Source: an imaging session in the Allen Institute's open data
# A motor cortex neuron that quietened for the drink and burst afterwards

A mouse was offered a bargain: make one neuron in motor cortex fire, and a water spout will come within reach. It collected 82 rewards in a row, which looks like mastery. Yet the spout crept forward even when the neuron was silent, fast enough to arrive unaided. The neuron, meanwhile, produced four fifths of its above-threshold activity after the mouse had finished drinking, when firing mostly just postponed the next trial. The task's rules alone would have put two thirds there. The cell's own contribution was a lull during the drink and a surge after it.

With so little riding on the chosen cell, the session shows what a patch of superficial motor cortex does around a nearly guaranteed reward. Some cells fire as a trial starts, one fires during the wait, and a few fire as the spout arrives. Many fall quiet during the drink, and another group takes over afterwards. The chosen neuron belonged mainly to that last group.

## The cells and the task

The cells lay 125 µm deep in primary motor cortex, in upper layer 2/3, of a male mouse four and a half months old. Excitatory neurons expressed the calcium indicator GCaMP6s, which brightens when a cell fires. Activity is given as ΔF/F, the percentage rise above a cell's baseline fluorescence. Twenty-one cells picked by the experimenter were followed at 19 frames per second, through about three and a half minutes of rest and 21.5 minutes of task.

One of them, the conditioned neuron, controlled the spout. Each trial began with the spout withdrawing and a cue sounding. Activity above a threshold sped the spout towards the mouse, and nine steps within ten seconds brought it into position, where a lick released water. The protocol then triggered a pulse of blue light, and the next trial could not start until the neuron had gone quiet. The threshold was raised after the fourth trial to about twice the baseline fluorescence, so most figures for the conditioned neuron refer to the 78 rewarded trials that followed.

Other work sets the expectation. In this task mice typically raise the conditioned neuron's activity within tens of trials, mainly in the second before reward, while most neighbours change little (Daie and colleagues, 2026, bioRxiv preprint, PMC12991118). That study chose busy cells with weak trial responses, as may have happened here. How much practice this mouse had had is not recorded.

Most cells here were sparsely active. The median cell produced 2.1 detectable calcium events per minute (range 0.7 to 6.5) and spent 6% of the task above 100% ΔF/F. A typical event rose by 140% and decayed halfway in about a second. Such events probably reflect clusters of spikes, with single spikes going unseen. The conditioned neuron was the busiest cell, above that level 42% of the time. Below, a burst means a rise in this neuron of at least 150% within 0.6 seconds.

## The neuron set when water came, but water came anyway

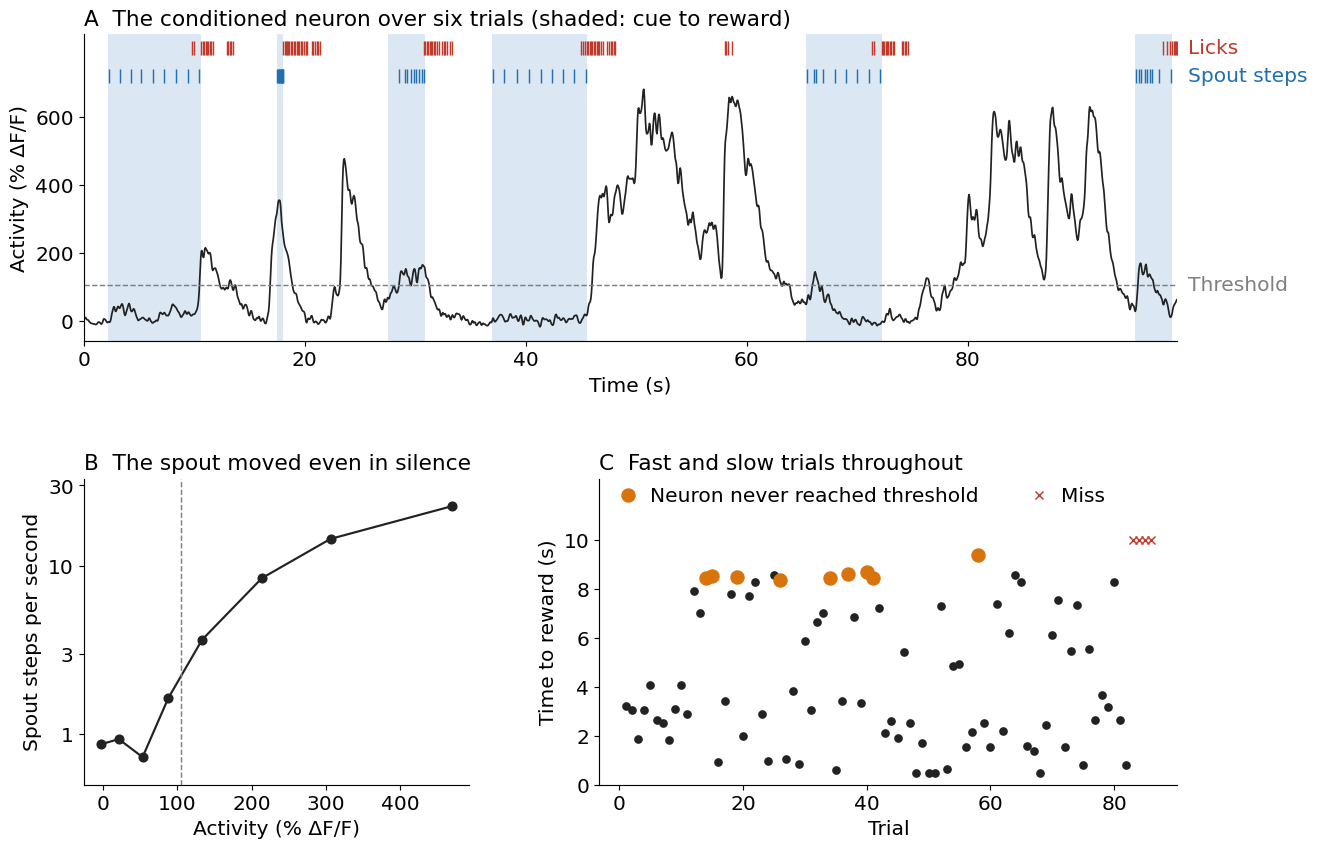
The neuron had real control. At its highest levels the spout made about 23 steps per second, and the fastest reward came 0.46 seconds after the cue. Activity in the first 1.5 seconds of a trial strongly predicted how soon the reward would come (rank correlation −0.77).

But with the neuron at baseline, the spout still stepped about once a second. On nine trials the neuron never reached threshold, and all nine were rewarded, after 8.4 to 9.4 seconds, just inside the deadline. The task settings specify no free movement. A small offset in the control voltage is one unconfirmed possibility.

The 95% success rate therefore says little about the circuit. Firing bought an earlier reward, at a median of 3.1 seconds against 8.5 for doing nothing. The teaching signal was probably weak, because silence also ended in water.

## Its largest activity came after the drink, partly because of the rules

The time from cue to reward made up 29% of the session but held only 6% of the neuron's above-threshold fluorescence. Drinking held 13%. The interval from the last lick to the next cue made up 51% of the time and held 81%. Most of this contrast comes from the rules, since activity shortens a trial and lengthens an interval. The same episodes of activity, shuffled in time and played through those rules, put 7% in the trial, 26% in the drink and 67% afterwards (chance range 61 to 72%).

What belongs to the cell is the shift from the drink to its aftermath. Between 1.5 and 3 seconds after reward it averaged 72% ΔF/F, and from two to six seconds after the last lick 191%. Shuffled activity gave about 150% in both windows. The neuron's 101% in the four seconds after the cue matched chance.

A burst occurred in 56 of the 82 intervals after a reward, the first typically starting two seconds after the last lick. From a quiet state, the neuron was as likely to start bursting in the first three seconds of a trial as between trials (8.5 and 8.2 times per minute). Between trials, however, these bursts were larger, peaking at a median of 540% against 290%, and burst followed burst. The cell stayed above threshold for up to 18 seconds at a stretch during the task, whereas its longest stretch at rest was 4.4 seconds.

This had a price. The neuron delayed the next trial after 44 of the 78 rewards, by a median of 5.4 seconds. In total it saved 320 seconds by hurrying the spout and lost 272 seconds by holding up trials. The net gain over a silent neuron was 48 seconds in 19 minutes, about 4%. Being busy explains most of the cost: shuffled activity lost about 210 seconds.

The late activity did not depend on the neuron's own success. It averaged 192% after the nine rewards that the cell had done nothing to earn, the same as overall. Nor was it produced by the brain shifting under the microscope, as it was nearly as large when the image was still as when it was displaced (191% and 223%). The brain was fairly still after drinking, displaced in 18% of measurements against 49% during trials, which argues against vigorous movement such as grooming. The drive may come from a subtler movement, or from the preparatory state described by Daie and colleagues, in which some cells stay active from reward until the next trial. Both are guesses, and no video was available.

## Drinking quiets many cells, and some return in order

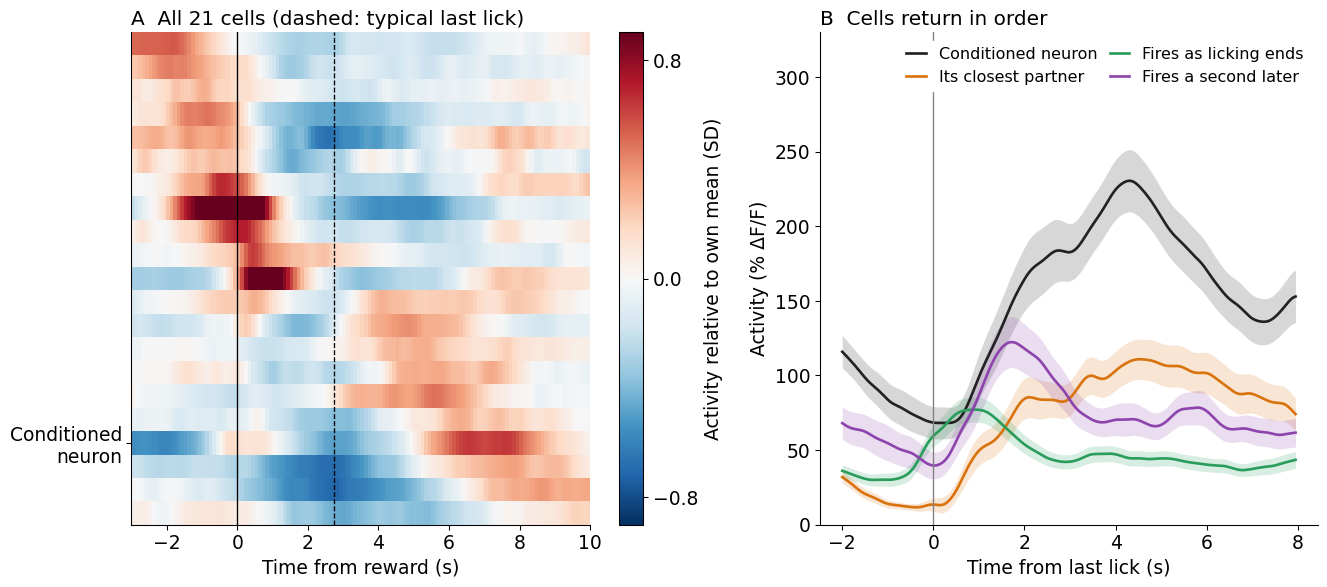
The mouse licked about seven times a second for a median of 2.7 seconds after each reward. A few cells marked the start of this bout. The clearest, called the reward cell here, rose by an average of 57% as water and licking began. Then much of the population went quiet. Between 1.5 and 3 seconds after reward, 12 of the 21 cells were reliably below their own session average (eight after discounting the shared background glow) and only one was above it. Among the conditioned neuron's 20 neighbours, events fell from about 2.1 to 1.2 per cell per minute during sustained licking. The dip therefore involves less firing, beyond any dimming of the background.

Six cells came back in stages. One reached half of its peak at the moment of the last lick, and a second did so 0.9 seconds later. The conditioned neuron and its most closely correlated partner followed at about 1.5 seconds and peaked after four. Two more cells recovered at about three and five seconds. These stages appeared in odd and even trials separately, although they describe averages and no cell fired on every trial. Seven cells, including the conditioned neuron, rose reliably above their session average two to six seconds after the last lick.

One rival explanation cannot be fully dismissed. The blue light pulse began 2.3 seconds after reward and lasted one to five seconds. Where it was aimed is undocumented, and the mouse had been injected with an unnamed virus, so some cells may have been light-sensitive. The pulse cannot have started the dip, which was already under way, and the two earliest cells followed the duration of licking and not that of the pulse. For the conditioned neuron the answer is less clear. Its first burst was only loosely timed to the last lick, and was at least as closely related to the end of the pulse. Longer pulses did not bring more activity, however, and those after the four missed trials brought no bursts.

Other work places the coding of licks in a tongue and jaw region of motor cortex (Neuron, 2019, PMC6859494). One guess is that the cells sampled here serve other movements, which pause while the mouse drinks and resume in a habitual order. These data cannot separate local inhibition from a withdrawal of excitatory input.

## Slow trials expose a start, a wait and an arrival

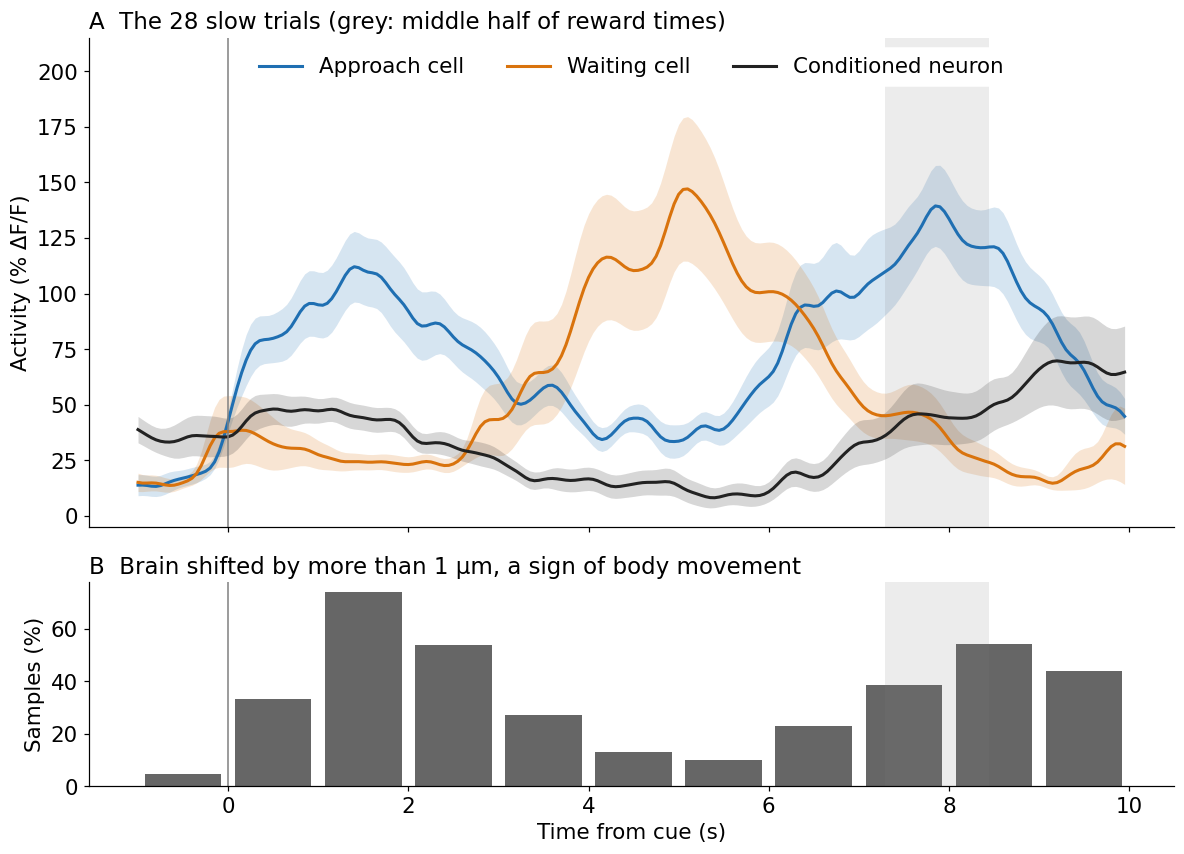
The creeping spout provided an unplanned experiment. On 28 trials the reward took more than six seconds, which pulled apart events that normally overlap.

The start of a trial excited eight of the 20 neighbours. The strongest of them, the approach cell, reached 104% in the second second of slow trials, sank to 41% in mid-trial, and climbed to 182% around the moment of reward (flattened in the figure by scattered reward times). It was about as active at reward on fast trials (162%), where start and arrival overlap. On isolated spout steps with no tongue contact, its activity changed by less than 25% for steps two to seven, but rose by 100% for the eighth, one short of the reward position (12 cases).

Small brain displacements, a rough sign of body movement, had the same two humps. The brain was shifted sideways by more than a micrometre in 53% of measurements during the first three seconds, and in only 12% from four to six seconds. The approach cell tracked this displacement more closely than any other cell (correlation 0.47). Movement-related activity is known to be widespread in the mouse brain (Nature Neuroscience, 2025, PMC12779545). This cell may signal bracing, whisker contact or the first reaches of the tongue, which touched the spout before the reward on 21 of these 28 trials.

Another cell filled the lull. This waiting cell averaged 29% in the first two seconds and 120% from four to six seconds. It produced a large event during the wait on 13 of the 28 slow trials, typically about four seconds after the cue. Such events were four times as frequent during waiting as at other times (6.2 against 1.4 per minute). They did occur elsewhere, so the cell is more likely to mark a recurring behavioural state than to act as a clock. A second cell showed a weaker and less certain version of the pattern.

The conditioned neuron nearly stopped during the wait. Its rate of new bursts fell from 8.5 per minute in the first three seconds to 0.9 per minute afterwards, although a burst would still have brought water sooner. Some of this fall is selection, since trials with an active neuron end early. Together with the stillness and the waiting cell, however, it suggests that the mouse made one attempt and then let the spout come.

## The same neuron burst in two kinds of company

The cells were, on average, nearly independent. The mean correlation between pairs was 0.04 in the task and 0.08 at rest. Against that background the conditioned neuron had one strong partner, correlated at 0.53 during the task and already at 0.63 beforehand. Their coupling thus predated the day's conditioning. Across all pairs, the pattern of correlations at rest partly carried over into the task (correlation 0.39, well beyond chance).

The partner mainly accompanied the bursts that earned nothing. It stood at 168% during bursts between trials, and at about 70% during the 38 bursts within or just before trials. The approach cell did the reverse, at about 20% and 128%. Much of this contrast follows from each cell's preferred phase of the trial, so it does not show that the cells drive one another.

The neuron's smaller trial bursts and larger late bursts thus belonged to different population states. It may receive two sources of drive, one linked to the start of a trial and one to the aftermath of drinking. The interface reads a single cell and could not tell them apart. Learning would then have to strengthen the first without strengthening the second.

## The bursts moved earlier, but the mouse gained little

Across successive thirds of the 78 trials, the median time to reward was 3.9, 3.4 and 2.9 seconds. That trend was too weak to separate from trial-to-trial scatter (p = 0.17). Activity in the last second before reward, where published learning is concentrated, showed no trend. Neither did the activity after drinking. A full cycle from cue to cue took 15.0, 14.2 and 15.6 seconds, so water came no more often at the end than at the beginning.

Timing did change, most clearly in mid-session. Activity in the first second after the cue went from 72% to 141% and then 108% across the thirds (rank correlation with trial number 0.32, p = 0.004), while the average over the first three seconds stayed near 110%. But activity just before the cue rose with the same trend, and the increase that followed the cue did not reliably grow. Of the 11 rewards won in under a second, nine came from bursts that had begun before the cue sounded.

Such a head start was possible because the check for quiet ended about three quarters of a second before the cue. A burst inside that gap no longer delayed the trial, and its slowly fading calcium signal drove the spout as soon as the trial opened. From a quiet state, bursts began in this gap at about 16 per minute, against 9 per minute at comparably late times after the drink. That difference is within chance (p = 0.15), so the head starts may be lucky remnants of the after-drink activity and need not reflect anticipation. Daie and colleagues found little change in their conditioned neurons before the cue.

## The task switched the circuit's state, and the last minute switched it again

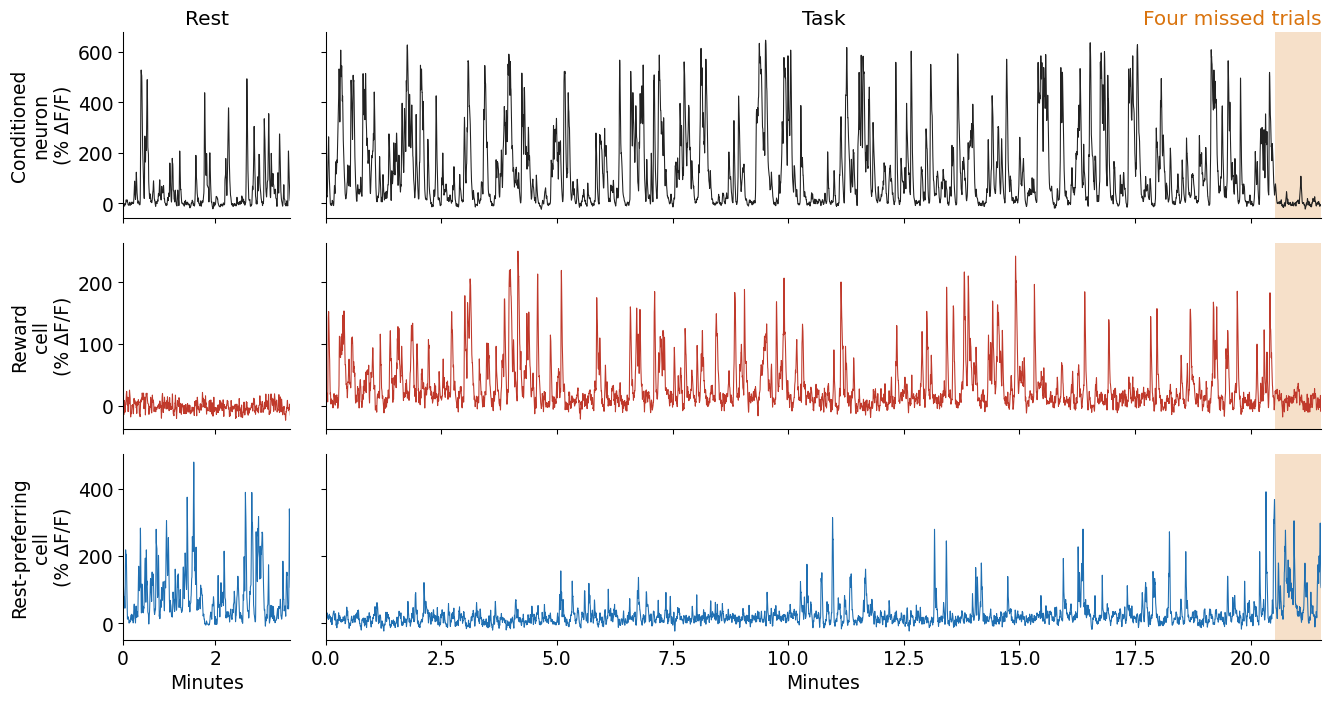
The biggest change in the conditioned neuron needed no gradual learning that day. Its mean activity was 58% at rest and 177% in the first two minutes of the task. The reward cell had no detectable events at rest and 2.5 per minute in the task. The cell that fires about a second after the last lick went from 13% at rest to 180% in the first minute. It then faded, to 119% in the second minute, 87% in the third and 52% thereafter.

A rest-preferring cell went the other way. It produced 10.3 events per minute at rest and only 0.8 per minute in the first ten minutes of the task. In the second ten minutes it crept back to 2.9 per minute.

In the final minute the regular free steps ceased, for unknown reasons. The spout made only two to four steps per trial, and the mouse missed all four trials. Now that its firing was needed, the conditioned neuron averaged 6%, lower than in any other minute of the task and far below its level at rest. It produced no burst in the last 68 seconds. The rest-preferring cell returned to 10.9 events per minute. The approach cell's response to the four trial starts faded from 157% to 79%, 22% and nothing.

Cells changing in opposite directions argue against bleaching or a loss of focus, and baseline fluorescence fell by only about 3% over the task. Cause and effect are harder to assign. Losing the rewards may have removed the drive to the conditioned neuron. The mouse may also have been disengaging already, since the rest-preferring cell had begun to fire strongly just before the last reward. Four trials cannot decide between these.

## What one session supports

These are 21 hand-picked cells in one mouse, and each named cell above is a single example. Their signals include some light from surrounding tissue, and their positions were unavailable.

Within those limits, the conditioned neuron's activity depended more on being in the task, and on the phase of the drinking cycle, than on the day's practice. The broader suggestion is that a neuron wired to an interface brings its existing behavioural role with it. When reward barely depends on the cell, that role may continue to govern its firing.

